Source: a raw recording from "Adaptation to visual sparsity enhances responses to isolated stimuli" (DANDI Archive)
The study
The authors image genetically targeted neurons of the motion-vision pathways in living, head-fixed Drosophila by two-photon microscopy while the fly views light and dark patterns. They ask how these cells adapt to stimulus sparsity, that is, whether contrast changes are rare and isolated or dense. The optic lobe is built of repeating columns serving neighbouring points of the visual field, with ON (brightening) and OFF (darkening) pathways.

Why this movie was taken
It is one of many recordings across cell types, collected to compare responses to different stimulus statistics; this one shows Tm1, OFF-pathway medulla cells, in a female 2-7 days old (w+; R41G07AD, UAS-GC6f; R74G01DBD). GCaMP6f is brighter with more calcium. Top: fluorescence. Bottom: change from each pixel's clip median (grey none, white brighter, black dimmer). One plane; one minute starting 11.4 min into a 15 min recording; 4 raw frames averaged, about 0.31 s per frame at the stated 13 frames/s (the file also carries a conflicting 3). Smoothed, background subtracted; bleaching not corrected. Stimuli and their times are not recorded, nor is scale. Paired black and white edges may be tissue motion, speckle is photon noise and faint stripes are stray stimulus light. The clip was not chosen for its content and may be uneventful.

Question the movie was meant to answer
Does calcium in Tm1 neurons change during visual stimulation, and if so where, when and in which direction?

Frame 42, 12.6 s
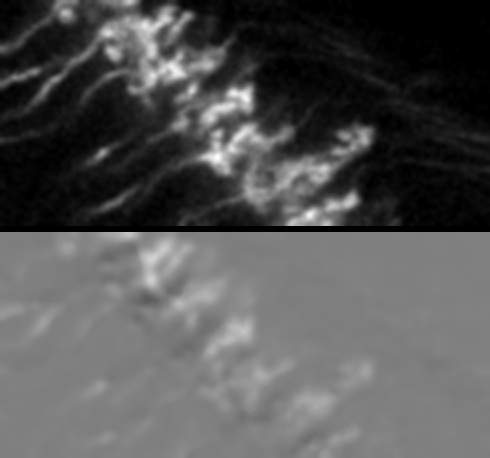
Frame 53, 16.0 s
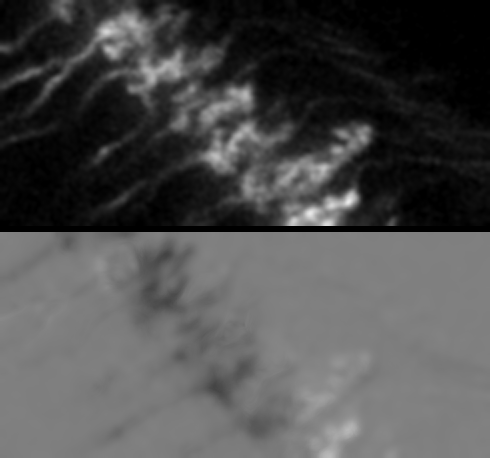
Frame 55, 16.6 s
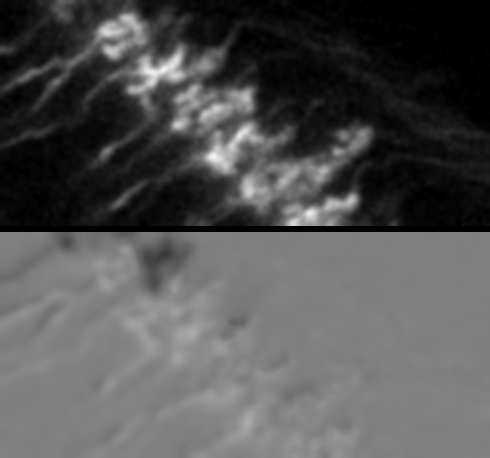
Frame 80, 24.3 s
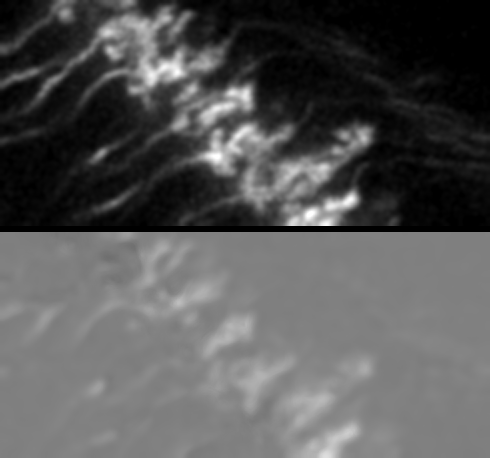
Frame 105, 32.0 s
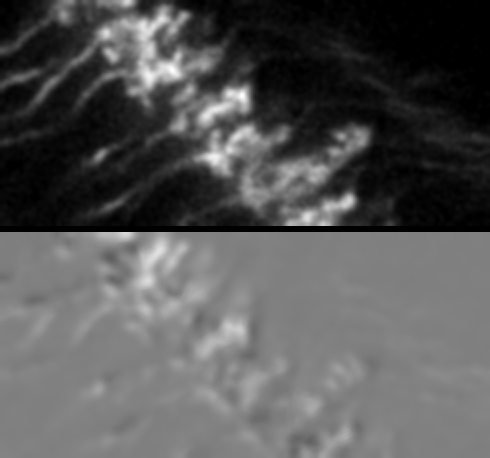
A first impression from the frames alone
Brief calcium dips cross neighbouring columns in one order before the second trough and in the opposite order after it. Seen: the lower arbors dip and refill about one frame (about 0.3 s) before the upper tufts at 11.4-11.7, 15.7-16.0 and 34.2-34.5 s. After the second trough the upper tufts lead by a similar interval (38.2-38.5, 40.6-40.9, 46.2-46.5 and 47.1-47.4 s). At 16.0 s the lowest arbors are already refilled while the upper and middle ones are low; at 40.9 s this is mirrored. Inference: a pattern crosses retinotopic columns at similar speed in two directions, with the quiet gap marking the switch. A fixed latency in particular cells or the scan order would not change sign. Locally generated spread between columns is a less likely alternative, because it would have to reverse direction.

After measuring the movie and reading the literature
Calcium changes sweep Tm1 columns, then reverse order
In one fly, calcium dips and rises pass along a row of visual neurons in one order for about half a minute and, after a brief drop in the signal, in the opposite order, most likely because the picture shown to the fly moved one way and then the other.

What cannot be tested comes first. There is no stimulus log, no unaveraged data and no receptive-field map, so the cause of this sweep is inferred; only its order is seen, in one fly.

Tm1 cells form one arbor per column, and neighbouring columns view neighbouring points in space. If an image slides past the eye, the columns should tell the same story with a delay, and the delay should change sign when the image slides back. The pixels show this. From 7 to 34 s the lower columns lead the upper by one averaged frame, 0.31 s; from 39 to 60 s the order is opposite. It holds in 8 of 8 short windows before the second trough and 6 of 6 after it, and in 28 of 28 and 26 of 28 pairs of positions. Single dips are noisier: of 18 lower dips, 13 fit, 3 have no partner and 2 run the wrong way. The delay is graded along the band and nearly absent across it; the gradient is tighter before than after. Rises travel as well as dips.

Averaging did not make it: simulated averaging of a synchronous signal, or of one with a scan-sized delay, keeps its peak at zero, and the observed profile matches 3-5 raw frames. Registration does not matter. Regressing out measured movement weakens the peaks from 0.79 to 0.62 and from 0.72 to 0.56 without removing the reversal. Slow focus shifts remain.

Two of five other movies reverse order. L3 shows four isolated sweeps, two each way, and scores zero during synchronous events, a useful check on the measure; one Tm1 movie reverses near 48 s. The second other Tm1 movie and both Mi1 movies do not show a clear reversal. Their stimuli are unknown, so this is not a test of absence.

Best explanation, about 90%: a moving pattern that reversed direction after an interruption of 2-3 s. Equal speed in both directions is only approximate. I found no replayed or mirrored scene across the switch, and the order before the first trough is unreadable. Waves arising within the tissue are not excluded but would have to reverse at the pause.

The source paper could not be opened; its abstract does not report this. The nearest paper opened, PMC8371135, shows that Tm1 responds within a small region of the screen, from which ordered activation by motion follows. The observation is real and the first reader read it well, but it is ordinary: a retinotopic readout of what was probably the stimulus.

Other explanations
1. Raster scan: a fixed scan cannot reverse, and a simulated 77 ms lag keeps its peak at 0. Under 1%.
2. Tissue motion or focus: the sign reversal persists without registration and, weaker, after regressing out the shifts. Slow out-of-plane shifts at 31-34 and 41-46 s are not fully removable. About 2%.
3. Frame averaging or bin mixing: simulated averaging of a zero-lag signal stays symmetric. It can distort sub-frame values, not create the reversal. Under 1%.
4. Fixed latency differences between cells: cannot change sign. Under 1%.
5. Activity generated and spread within the tissue: would have to reverse at the trough and keep direction for 20-30 s. Not excluded without a stimulus log. About 2%.
6. Retinal or eye movement across a static pattern: would need one-way drift for 30 s. About 2%.
7. A stimulus with ordered local changes that is not a translating image, such as sequential flicker: same class of explanation, not separable here. About 3%.

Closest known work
Nearest opened: PMC8371135 (passages read). GCaMP6f in Tm1, Tm2, Tm4 and Tm9; all respond positively to dark bars in a constrained screen region, Tm1 does not respond to bright bars, and Tm9 was tested with moving gratings. Same: local Tm1 receptive fields, so motion must activate columns in order. Differs: no sweep or reversal across columns in the passages read. What is left as new: only a direct view of the ordered, reversing activation in one Tm1 movie, an expected consequence and not a new principle.
PMC13211874 (opened, passages only): Tm1 as C2/C3 target and T5 input; no column lag.
Not opened, abstracts only: PMC5582866 (T4/T5 directional tuning); PMC8658541 (receptive-field mapping with drifting patterns); PMC7467221 (model travelling waves in visual cortex, not fly).

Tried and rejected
Looped scene: no autocorrelation peak above 0.3 before the trough; 0.43 at 12.3 s after it, not pursued. Same scene replayed forwards or backwards: best |r| 0.38, at a short overlap. Comparing speeds from slopes (0.50 vs 0.30): too coarse. Reading the order of the large troughs or of 0-3 s: too coarse or too short. My earlier statement that axon stalks mostly share their tuft's delay is narrowed to the upper stalks. Circular shifts also destroy shared signal, so their p values for other movies overstate; order shuffles are the better guide. Two windows show this: other2 12-24 s has shift p 0.002 but order p 0.092, and other6 0-15 s has shift p 0.012 but order p 0.333. Other6 31-46 s is -0.24 (order p 0.046), uncorrected for about 20 windows.

